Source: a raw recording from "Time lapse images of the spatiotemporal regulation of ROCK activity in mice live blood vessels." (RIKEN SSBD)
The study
Subcutaneous arterioles of living mice were imaged by two-photon microscopy before and after focal laser ablation, used as a model of vasospasm. Mice expressed FRET biosensors (ROCK, ERK or PKA) or a smooth-muscle calcium sensor; some received fasudil, hexamethonium, atropine or PBS.

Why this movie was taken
It is one of several ablation recordings across drug and control groups. This mouse had atropine (muscarinic receptor blocker), presumably beforehand; dose unknown. The file name mentions "Duration", but what was timed is not stated. Grey is the sum of two near-identical emission channels, probably a widely expressed FRET biosensor (label not recorded); it shows structure, not enzyme activity. Single panel, one optical plane, 186 x 74 µm, 0.290 µm/pixel; 112 frames, 1.26 s apart, 0-140 s. Frames 1-25 are baseline; 26-37 are black (no images); imaging resumes at frame 38 (46 s). Ablation is inferred to fall in this gap, exact moment unknown; the saved target spot, presumably the ablation site, is 44% across, 37% down. Frames are means of two raw frames, smoothed, fixed contrast, without motion or focus correction, so shifts may occur. Oblique lumen streaks are probably moving blood cells.

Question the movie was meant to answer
Under atropine, does the arteriole's structure or calibre differ after focal ablation from baseline, and if so where and for how long?

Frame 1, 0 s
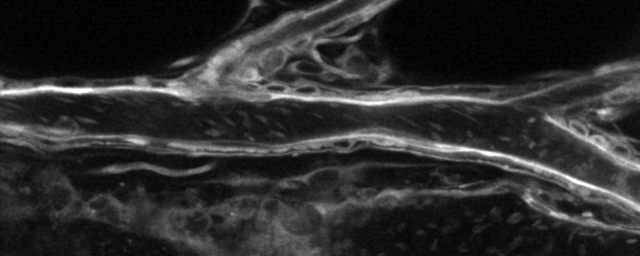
This small arteriole under the skin of a living mouse sets local blood flow by changing its calibre. Its lumen, about 9 to 15 µm wide here, carries blood cells that appear as oblique streaks. An endothelial lining and a thin coat of smooth muscle probably together make up the bright wall, though the label cannot separate them. Ring-like profiles outside the wall, near the upper branch and in the crotch of the downstream fork, are probably smooth muscle or perivascular cells whose sensor is excluded from nuclei. The wider space below, holding scattered blood cells behind a thin wall, is likely a venule.

In arterioles generally, smooth muscle contracts when calcium activates myosin light-chain kinase, and ROCK sustains tone by inhibiting myosin phosphatase. Endothelial signals such as nitric oxide oppose this, and muscarinic receptors can engage either side. Focal ablation, apparently aimed at the upper wall just beside the branch, will test whether injury provokes constriction with those receptors blocked by atropine.

For now the vessel is intact and open: both walls are continuous and the streaks suggest flow. The lumen is already mildly narrower between branch and fork, so later constriction must be judged against this baseline shape, which could reflect resting tone or the plane of section.

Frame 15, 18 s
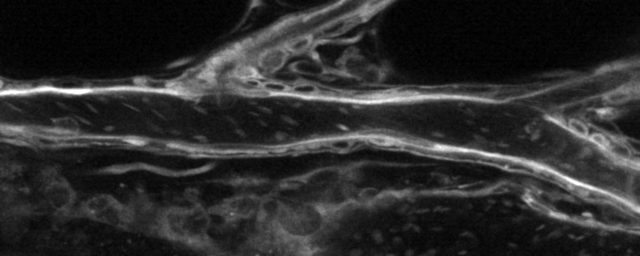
The arteriole holds steady tone through this stretch of baseline. Its lumen stays about 9 µm wide at the narrowing and 13 µm upstream, and neither the branch nor the fork closes or opens. Smooth-muscle force is therefore roughly balanced against blood pressure, with no visible vasomotion, although 18 s is too short to exclude slow cycles. The lower wall at the narrowing changes outline slightly around 3 s and 15 s, then recovers, which fits tissue movement through the focal plane better than contraction.

Blood is flowing: a new set of streaked cells fills the lumen in each image, too fast to follow individually or to give direction. Larger, rounder profiles, probably leukocytes, appear briefly upstream and at the fork around 3 s. A faint rounded profile stays by the lower upstream wall, perhaps an adherent leukocyte or a bulging endothelial cell. Cells also change from image to image in the presumed venule, so it too is perfused.

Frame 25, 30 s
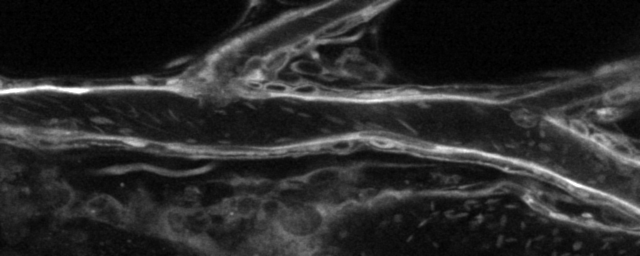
The arteriole ends its baseline with unchanged tone: the main lumen stays about 13 µm wide beneath the branch and 9 µm at the narrowing, and new streaked blood cells in each image show it remains perfused.

The side branch seems to open between 26 and 30 s, when a dark channel appears along its core and reaches the parent vessel. Dilation is unlikely, because the branch's outer edges hardly move while neighbouring ring profiles change shape and a new one appears in the lower wall at the narrowing. The tissue has probably shifted slightly through the focal plane, exposing more of the branch lumen. This matters beside the ablation target, where a similar shift later could mimic a calibre change.

Two pale, roughly 7–9 µm cells, probably leukocytes, appear near the branch mouth at 28 s and have left those positions by 30 s; another rounded profile is then at the fork. The one at the mouth is nearly round rather than streaked, so it was probably moving more slowly than the surrounding cells.

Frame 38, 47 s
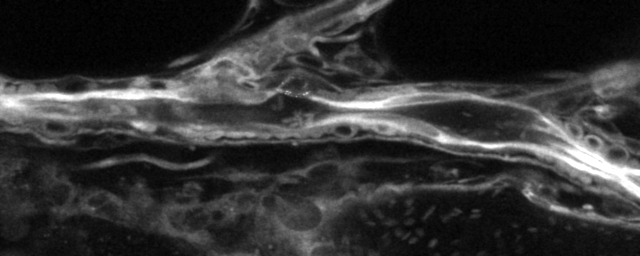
The arteriole has constricted sharply during the unimaged gap, so injury can evoke strong contraction despite atropine, if the dose was effective. The narrowing has shrunk from about 9 to 2 µm, the lumen under the branch to roughly 5–6 µm, and the upstream end and lower fork limb look nearly shut. The segment just before the fork stays wider, so contraction is uneven but reaches far from the target. The whole vessel has become thinner: upstream its outer diameter falls from about 20.5 to 16.5 µm. The lumen loses more, because the wall thickens inward and more rounded cell profiles appear in it, as expected when smooth muscle shortens around the vessel. A focal shift alone would not explain this, since the neighbouring venule wall keeps its place.

A dotted arc and dark gap in the wall at the target probably mark laser damage; the small clump beneath, made of rod-like pieces, is probably platelets. Few streaks remain in the lumen, suggesting reduced flow. Calcium entry and ATP from injured cells, with electrical spread through gap junctions, could drive this. Bright walls at the fork probably reflect crowded, folded tissue.

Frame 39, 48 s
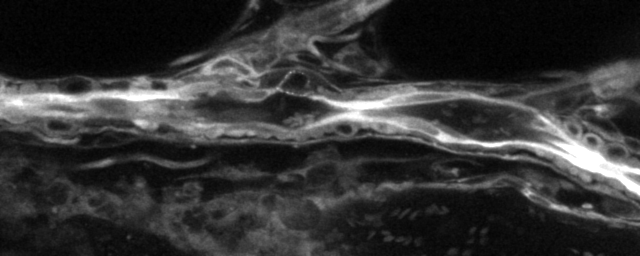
The arteriole is still tightening, or at least not relaxing: the inner walls at the narrowing now touch, leaving no visible lumen where a gap of about 2 µm remained a second ago. Upstream, hazy wall material fills more of the lumen, while the already reduced outer diameter changes by only about 0.3 µm, so most of this step is the lining folding inward. Some of this is a change of depth, because branch folds sharpen, a rounded profile in the tissue below fades and the lumen beneath the branch gains a dark notch. Closure in this one plane therefore need not mean complete occlusion.

The dotted arc at the target now outlines a dark-centred dome about 8–9 µm across, probably a damaged or swollen wall cell, though refocusing may simply have revealed it. The small clump stays nearby, against the lower wall. Beyond the narrowing, the still-open segment holds a few compact blood cells instead of many long streaks, suggesting slow or stalled flow. The presumed venule still contains blood cells in a changed arrangement, so they are still moving there.

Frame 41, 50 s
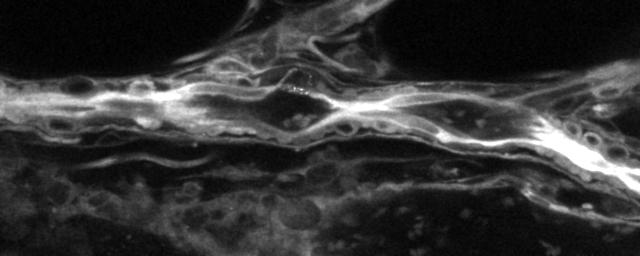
The arteriole stays clamped at the narrowing and is probably still contracting at both ends of the field. Inner walls remain in contact there, a second rounded profile appears beside the first in the lower wall, and bright, folded wall thickens at the fork, encroaching on the open segment before it. Upstream, hazy wall also brightens across the lumen. Meanwhile the lumen beneath the target becomes a clearer, diamond-shaped pocket, about 10 µm at its widest. This could be blood pushing out a weakened, injured wall, but a further small focal shift explains it as well.

The small clump in that pocket hardly moves, so blood there is nearly stagnant. The dome's outline breaks into scattered dots, as expected of a damaged cell losing its edge or leaving focus.

In the presumed venule, oblique streaks give way to scattered compact profiles. Slower cells are less drawn out by scanning, so venous flow has probably slowed too, consistent with reduced arteriolar supply, though two images cannot establish it.

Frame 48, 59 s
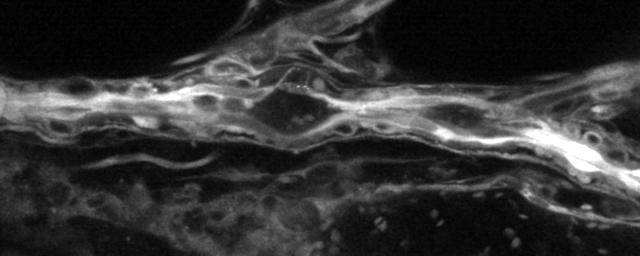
Constriction is spreading into the segments that were still open, leaving the injured spot as an isolated pocket. Just upstream of the target, the remaining lumen fills with bright wall between 50 and 55 s. Two dark ovals about 5–7 µm across, probably nuclei of endothelial or smooth muscle cells, then appear there and stay, as if shortening muscle had pushed the wall inward. The outer diameter creeps down as well, from about 15.7 to 15 µm upstream and 21 to 20 µm before the fork, so contraction is more likely than a slice through the curved wall's face.

Past the narrowing, the open segment before the fork shrinks from roughly 9 to 6 µm wide and about halves in length. The pocket stays 11–13 µm wide, perhaps because injured muscle there cannot contract while trapped blood resists collapse. Its clump shifts only slightly.

In the presumed venule, some compact cells drift only a few micrometres between images, supporting much slower flow. The dome's edge remains visible, so its earlier break-up was probably focus.

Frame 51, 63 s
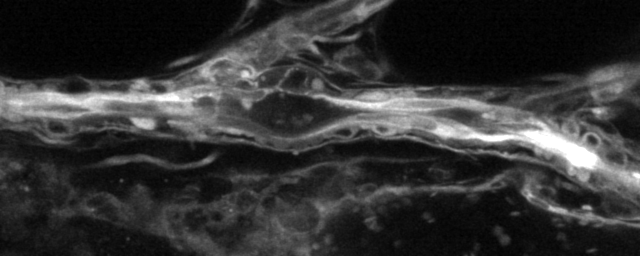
The arteriole now behaves differently on the two sides of its tightest point. Just before the fork contraction continues: the remaining lumen narrows stepwise from roughly 6–7 to 4 µm and shortens to about 11 µm while wall fills in from both sides, and an oval, probably nuclear, profile appears in its lower wall. At the narrowing, however, the inner walls that had been pressed together begin to part at 62–63 s, leaving a dim cleft about 2–3 µm wide that joins the tip of the pocket. Muscle there may be starting to yield, although the sensor is not being read as activity and a change of depth could expose a cleft.

The pocket beneath the target persists but flattens slightly, its peaked upper edge smoothing. The stagnant clump remains. Nearby nuclei fade and a bright profile appears by the branch, so some change is probably focal shift.

In the presumed venule, the same cells can now be followed: they creep together about 2 µm in 4 s, against the arteriole's assumed flow direction, past a wall that stays still. Drainage is therefore nearly stalled in this plane, strengthening the case for reduced perfusion.

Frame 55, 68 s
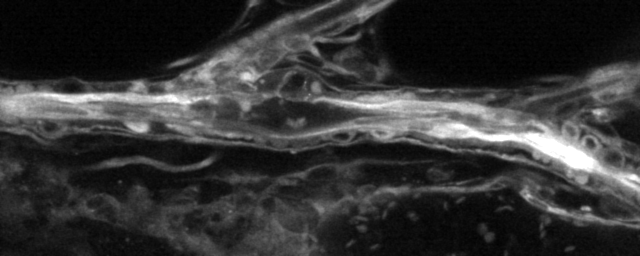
The arteriole is tightening at one end while it begins to ease at the other. Just before the fork, the lumen fades from a roughly 4 µm gap to a grey cleft of about 2–3 µm, with most of the change by 66 s. The vessel there shifts about 2 µm toward the presumed venule and its outer diameter edges down to about 19 µm, so wall is closing in as the segment moves. The lower wall there becomes scalloped into 3 µm bumps, probably smooth muscle cells bulging as they shorten. Upstream, the outer diameter has passed its minimum of about 15 µm and regains roughly 1 µm, and the cleft at the narrowing widens to 3–4 µm. Smooth muscle there has probably started, slowly, to give way.

The pocket beneath the target now clearly narrows, falling from about 12 to 8–9 µm deep as its lower wall flattens. As the cleft opens beside it, its trapped blood has somewhere to go. Its clump looks more compact and stays nearby, so blood remains stagnant.

In the presumed venule, a pair of rounded cells drifts 4–5 µm in 5 s, in the same direction as before. Drainage is thus very slow but not stopped.

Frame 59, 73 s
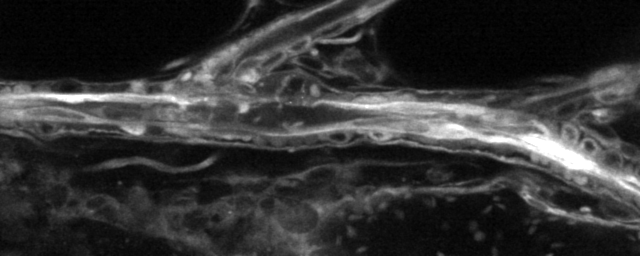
The arteriole remains strongly constricted, but its upstream part goes on easing. There the outer diameter rises smoothly, by another half micrometre to about 16.5–17 µm, and a grey compartment about 5 µm wide appears between sharper inner walls while the dark, nucleus-like ovals fade. Part of that view is a small change of depth, because between 69 and 71 s the branch walls, upstream wall and tissue beneath change together. Depth alone would not widen the vessel steadily, so slow smooth-muscle relaxation probably adds to it.

The side branch shows a continuous dark core lined by ring-like wall cells, so it is not fully closed.

At the narrowing the cleft stays about 3–4 µm wide, while the segment before the fork shows no reopening: contraction is now most complete there and at the lower fork limb. The pocket beneath the target has fallen to about 6–8 µm deep, with small, slightly rearranged clumps, so its blood is probably still nearly stagnant. The paired cells in the presumed venule advance only about 3 µm in 5 s, suggesting drainage remains very slow.

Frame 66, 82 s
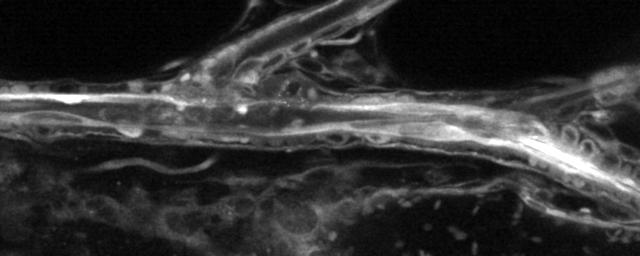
The arteriole stays largely constricted at least 36 s after injury: a cleft of only about 3 µm remains at the narrowing, and the segment before the fork does not reopen. Upstream the outer diameter is still rising slowly, to about 17 µm, so muscle there continues to ease. The walls tighten and shift at 78 s but return by 79 s; so brief a change along the vessel fits tissue movement through focus, not a contraction and relaxation.

By 82 s the pocket beneath the target has lost its dark, blood-filled interior and become hazy, with oval, nucleus-like profiles appearing, while its outer border holds still. Wall cells may be pushed into this space, but the damaged dome's dotted outline and a bright spot nearby change too, so a new depth could explain much of it. The side branch keeps a dark core, so it remains at least partly open.

In the presumed venule, cells creep roughly 0.4–0.5 µm per second in the same direction as before. Nearly still, they prove to be rods and discs about 2.5–3 µm long, too small for mouse red cells and probably platelets; in another widely expressed reporter mouse, platelets and leukocytes glow while red cells hardly do [PMC8037568]. A short chain lingering beside the wall from 78 s may therefore be loosely joined platelets.

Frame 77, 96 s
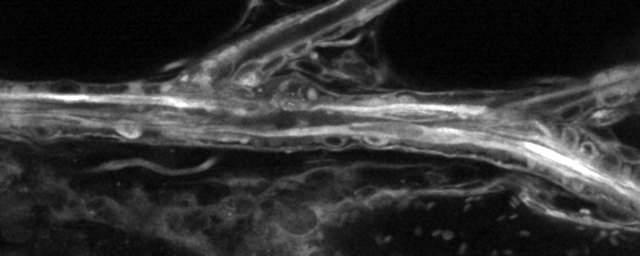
The arteriole remains constricted at least 50 s after injury, and at most about 65 s given the hidden onset, so atropine has not prevented a prolonged constriction in this animal. Its outer diameter upstream has levelled near 17–17.5 µm, between the 15 µm minimum and the resting 20.5 µm, and the narrowing keeps only a cleft of about 2–4 µm. The apparent squeeze at 96 s is doubtful. The pocket beneath the target flattens to about 4–5 µm and walls draw into parallel folds, but a similar view appears at 87 s and reverses by 91 s, as at 78 s. Tissue movement through focus explains these returns best. They recur about 9 s apart, so breathing sampled slowly is a possible cause; vasomotion is less likely because folds change abruptly while outer borders stay put.

When the earlier plane returns at 91–93 s, oval, nucleus-like profiles still occupy the pocket, supporting wall cells, not only blood, there. At the fork, a dark cleft about 1 µm wide becomes clearer from 91 s and persists across the later shift: perhaps a residual lumen or fold, too narrow to call relaxation.

In the presumed venule, cells now advance only about 0.1–0.2 µm per second, so drainage has almost stopped.

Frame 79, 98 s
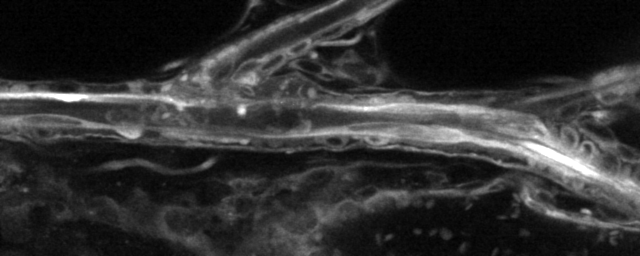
The arteriole now shows a narrow but nearly continuous lumen from the upstream end toward the fork, a further step in an easing that its upstream part and narrowing had already begun. By 97 s a channel separates the upstream walls and the pocket deepens; by 98 s a hazy gap about 3–5 µm wide extends through the narrowing into the segment before the fork, which had been closed. Upstream it is about 5–6 µm, and beneath the target about 6–7 µm, still well below baseline.

The outer diameter rises only about 0.3 µm in these 2 s and rounded profiles in the tissue below change at the same time, so part of the step is the end of the focal shift at 96 s, revealing a lumen that was already there. The vessel is nonetheless 2–3 µm wider outside than at its tightest, so smooth muscle has probably yielded as well.

No streaked cells appear in the channel, so brisk flow has not visibly returned. A bright 2–3 µm body at the pocket's upper wall and a granular cluster just upstream may be platelets, debris or injured wall cells.

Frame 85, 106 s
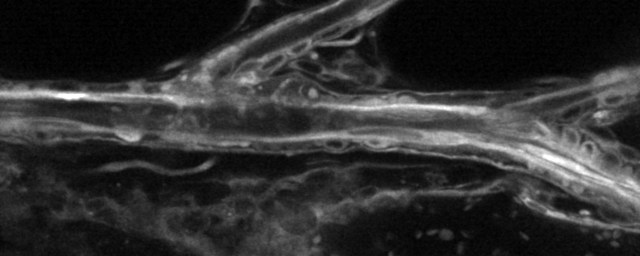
The arteriole keeps its narrow lumen for another 8 s, and it widens modestly, which makes early relaxation more likely than a lumen merely revealed by focus. The channel through the narrowing grows from about 3–4 to 5 µm, the space beneath the target reaches roughly 8 µm, and upstream it is about 6 µm, all still below baseline. At the fork, the compact bright wall of the lower limb gradually separates into strands with clearer dark clefts, as if crowded folds were loosening.

Focus still shifts at 105–106 s, when the domed outline near the branch sharpens and the bright body at the pocket's upper wall fades. That fits the earlier 9 s rhythm, but this time the shift does not hide the lumen, so sustained opening gains support without being proven.

Flow has not visibly recovered: the lumen lacks streaked cells, and the large round cell in the presumed venule stays essentially in place. Drainage there looks even slower than before, although that cell could be adhering.

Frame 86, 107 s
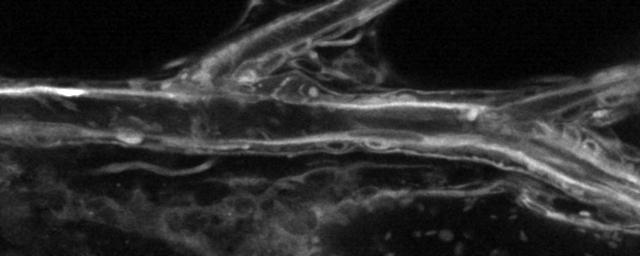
The arteriole's opening now reaches the lower limb of the fork, which had looked almost shut since injury. Within one image its compact bright core parts into a lower wall and a hazy space about 5–6 µm across, still crossed by a faint strand. The lumen also gains roughly 1–3 µm elsewhere: to about 7 µm at the narrowing, 9–10 µm beneath the target and 7–10 µm upstream. Relaxing smooth muscle would let pressure unfold the lining like this, and the limb's loosening over the previous seconds supports it.

The outer diameter grows at the same moment, by about 0.5–1 µm upstream and before the fork, so the vessel itself is expanding. Ring-like cells at the fork fade and the dome by the branch sharpens, so depth has shifted slightly too, but the presumed venule's cells stay almost fixed. Once muscle force falls just below blood pressure, a closed lumen can open abruptly, which would explain so fast a step.

A rounded body about 4 µm wide appears at the upper wall before the fork, perhaps a blood cell or bulging wall cell. Faint short streaks upstream could be moving cells, but brisk flow is not evident and venous drainage remains stalled.

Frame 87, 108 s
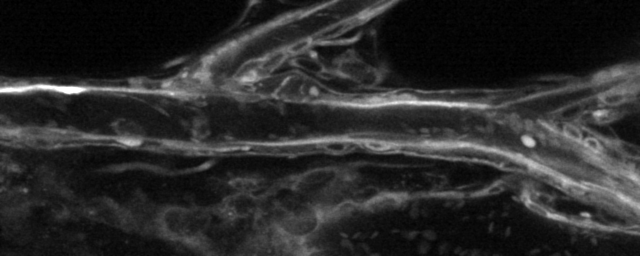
The arteriole keeps relaxing, and blood is probably starting to move again. The lumen gains another 1–2 µm along most of its length, to about 8 µm at the narrowing and 10–12 µm upstream and beneath the target, nearing its baseline of 9 and 13 µm. The outer diameter grows with it, by about 1 µm upstream to just over 20 µm, so the whole wall is being stretched outward by pressure; a focal shift would not do this.

The 4 µm body leaves the upper wall before the fork, and a similar bright oval lies free at the mouth of the lower limb. If it is the same one, it moved about 18 µm downstream in 1.3 s, so it was probably a blood cell or platelet clump rather than a bulging wall cell. Faint short profiles also appear in the lumen before the fork, where it had looked empty. A small pale tag now hangs into the lumen from the injured wall.

In the presumed venule, cells rearrange clearly, several as matching pairs, perhaps one cell caught twice by frame averaging. Drainage therefore seems to be recovering too, although flow remains far slower than at baseline.

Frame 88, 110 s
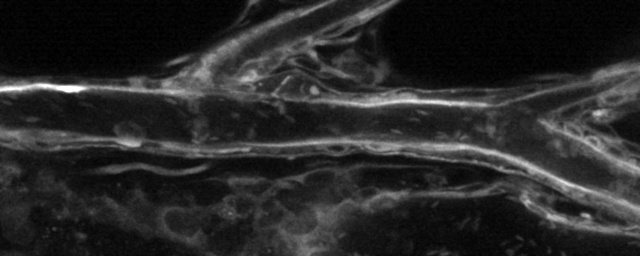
The arteriole has relaxed almost back to its resting calibre, and blood is moving through it again. The lumen is about 12 µm wide upstream and beneath the target and 9–10 µm at the narrowing, and the outer diameter has returned to its resting 20–21 µm. With onset hidden in the gap, the constriction took between about 63 and 79 s to reverse. Easing was slow at first, but roughly half of the outer recovery came in the last 4 s, as expected if smooth-muscle force fell below blood pressure and the lining unfolded.

The lower fork limb opens furthest now: its hazy contents clear into a dark channel about 7–8 µm wide between sharp walls, with some haze along the inner side of the fork. The free oval at its mouth has gone, probably carried off by flow. Short oblique streaks now lie along the parent lumen, and streaks replace the compact paired cells in the presumed venule, so both are probably moving faster, though streaks are still sparse.

The small pale tag on the upper wall at the target is probably platelets on damaged wall; it does not block the vessel in this plane.

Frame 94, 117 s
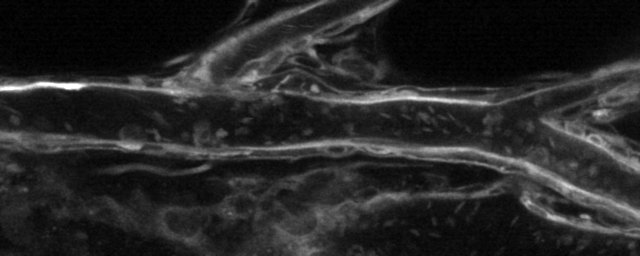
The arteriole has regained and slightly passed its resting calibre, and returning flow is refilling and washing it out. The narrowing is about 10–12 µm wide against 9 µm at baseline, the lumen upstream and beneath the target about 13–15 µm, and the outer diameter about 21.5 against 20.5 µm. Smooth muscle has probably given up some resting tone. The lower fork limb widens from roughly 9 to 12 µm as its inner haze clears by 112 s.

Reperfusion is uneven. A cell cluster gathers at the fork mouth around 111–112 s and lingers until 115 s, then separates; small rounded profiles spread into the lower limb by 116–117 s. They are probably platelets, since the labelled cells that drifted slowly in the venule were only about 3 µm long, and their spread supports the assumed flow direction. Long streaks upstream at 115 s and fine streaks in the side branch from 114 s show faster flow, while compact cells elsewhere suggest it remains slower than baseline.

Two rounded bodies about 7 µm across stay beside the lower upstream wall, probably adherent leukocytes; neither lies where the baseline one did, about 19 µm farther upstream. The wall tag at the target fades by 117 s, through detachment or a focal shift.

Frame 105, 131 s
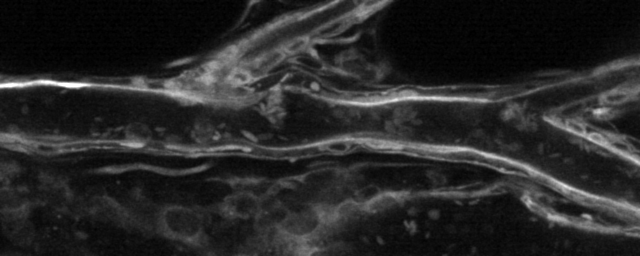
The injured wall is now growing a clot while the arteriole beside it contracts again. At the target a small mass is back on the upper wall from 118 s; it reaches about 8 µm into the lumen by 126 s and 11 µm by 130 s, then frays by 131 s. Stepwise growth from one anchor, built of pieces the size of single platelets, fits platelets accumulating on damaged endothelium or exposed collagen. In other biosensor mice of this kind, platelet thrombi can be followed growing and dissolving [PMC7383902]. A bright clump about 5 µm across also catches beside the adherent leukocyte-like cell at 118–121 s and is gone by 122 s.

From 124–126 s both walls move inward on either side of the target. The lumen at the branch mouth narrows from about 14 to 11 µm and the narrowing by about a quarter; the outer border draws in about 1 µm at both, while the far upstream vessel and deeper tissue hold still. This is probably a local contraction, perhaps driven by constrictors released from platelets. The lower wall opposite the clot does not move, as if muscle at the injury cannot respond. The lower fork limb stays near 12 µm.

By 131 s streaks give way to compact cells, and petal-like clusters, probably platelet aggregates, lie downstream, so flow has probably slowed again.

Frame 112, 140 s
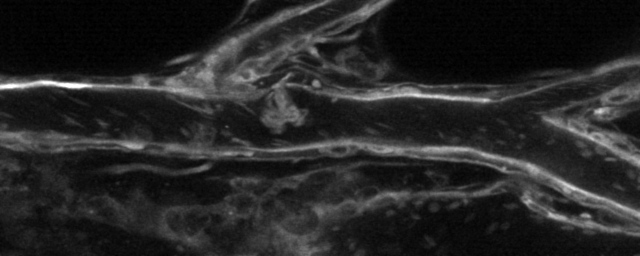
The clot at the injured wall keeps growing, yet blood speeds up again around it. Still rooted at the target, it widens from about 8 to 14 µm and reaches roughly 13 µm into the lumen, leaving a gap of about 4–5 µm in this plane. Its frayed tip spreads on both sides and rounds into a folded, two-lobed mass by 139–140 s, as expected if platelets keep adding and packing.

The compact cells give way to oblique streaks from about 135–136 s. Petal-like clusters beyond the clot grow and drift toward the fork from 134 s, and the large one at 136 s is gone by 137 s. They are probably platelet aggregates shed from the clot or formed in its wake, and they could lodge in smaller vessels out of view. A ring-like cell by the lower wall holds its place, supporting adhesion.

The local contraction flanking the target reverses. The narrowing, down to about three quarters of its earlier width until 135 s, reopens by 139–140 s; the outer border moves out with it, and the side-branch channel reappears, containing streaks. Walls inside and out returning together, while deeper tissue stays still, fit brief contraction and relaxation better than a focal shift.

The arteriole thus ends slightly wider than at rest, with a growing clot as the lasting injury; atropine's effect needs the control animals.

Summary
An arteriole regulates blood flow by balancing smooth-muscle force against blood pressure. From 0 to 30 s this vessel was open and perfused, with a lumen about 13 µm wide upstream and 9 µm at the narrowing. When imaging resumed at 46–47 s, it had constricted from the upstream end to the fork. The inner walls touched at the narrowing by 48–50 s, and the outer diameter upstream fell from about 20.5 to 15 µm by 62 s, so the whole vessel shrank as its wall thickened and folded inward. Blood stagnated, and cells in the presumed venule slowed to a creep. From about 62 s the upstream part and the narrowing began, slowly, to ease, while the segment before the fork kept closing until about 68 s. A nearly continuous lumen appeared at 97–98 s; between 106 and 110 s the vessel sprang open to near baseline, inside and out, as smooth muscle probably relaxed. Flow returned unevenly. From 118–122 s a mass, probably a platelet clot, grew from the target wall and projected about 13 µm into the lumen by 140 s. The vessel on either side contracted briefly at about 124–137 s, then reopened.

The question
Partly answered. In this atropine-treated mouse, calibre fell sharply along the whole visible parent vessel and lower fork limb, first most completely at the narrowing (48–60 s), later before the fork. It was clearly recovering by 107–108 s and near baseline at 110 s. With onset hidden in the 30–46 s gap, constriction lasted about 63–79 s. Structure remained altered: the target wall carried a clot at 140 s. Outer and inner borders changed together, so focal shifts do not explain the main course, though they blur exact widths. Other recordings show how variable this is: two other atropine vessels reopened away from the target about 40 s after imaging resumed, a third stayed shut at the target to its end, and a control vessel also constricted. Without matched durations across groups, a known dose or a readout of ROCK activity, this movie cannot show whether atropine changed the response.

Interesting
First, the clot became prominent only after flow resumed (118–140 s), though a small tag was visible from 108 s. Reflow may deliver platelets to exposed wall. Its pieces, and the cells in the stalled venule, are about 3 µm long, which suits platelets rather than red cells. The timing is clear within this plane, the composition probable. Labelled platelets and fibrin, imaged in volumes with and without platelet blockade, would test this.

Second, the injured segment seemed unable to contract. A pocket beneath the target stayed open while neighbouring segments closed (50–63 s), and in the second, local contraction the walls moved in on both sides while the lower wall opposite the clot did not. Injured muscle may contract poorly, or trapped blood may have resisted collapse the first time. Confidence is moderate. A smooth-muscle calcium sensor with volume imaging, and ablation at different sites, could separate these.

Third, the vessel ended wider than it began: the narrowing about 12–13 against 9 µm, and the outer diameter upstream about 21.5–22 against 20.5 µm. This could be loss of resting tone or reactive dilation after stasis. Because inner and outer borders agree at several places, a different plane is a less likely cause, so confidence is moderate. Longer volumetric recording, with nitric oxide synthase inhibited in some animals, would help.

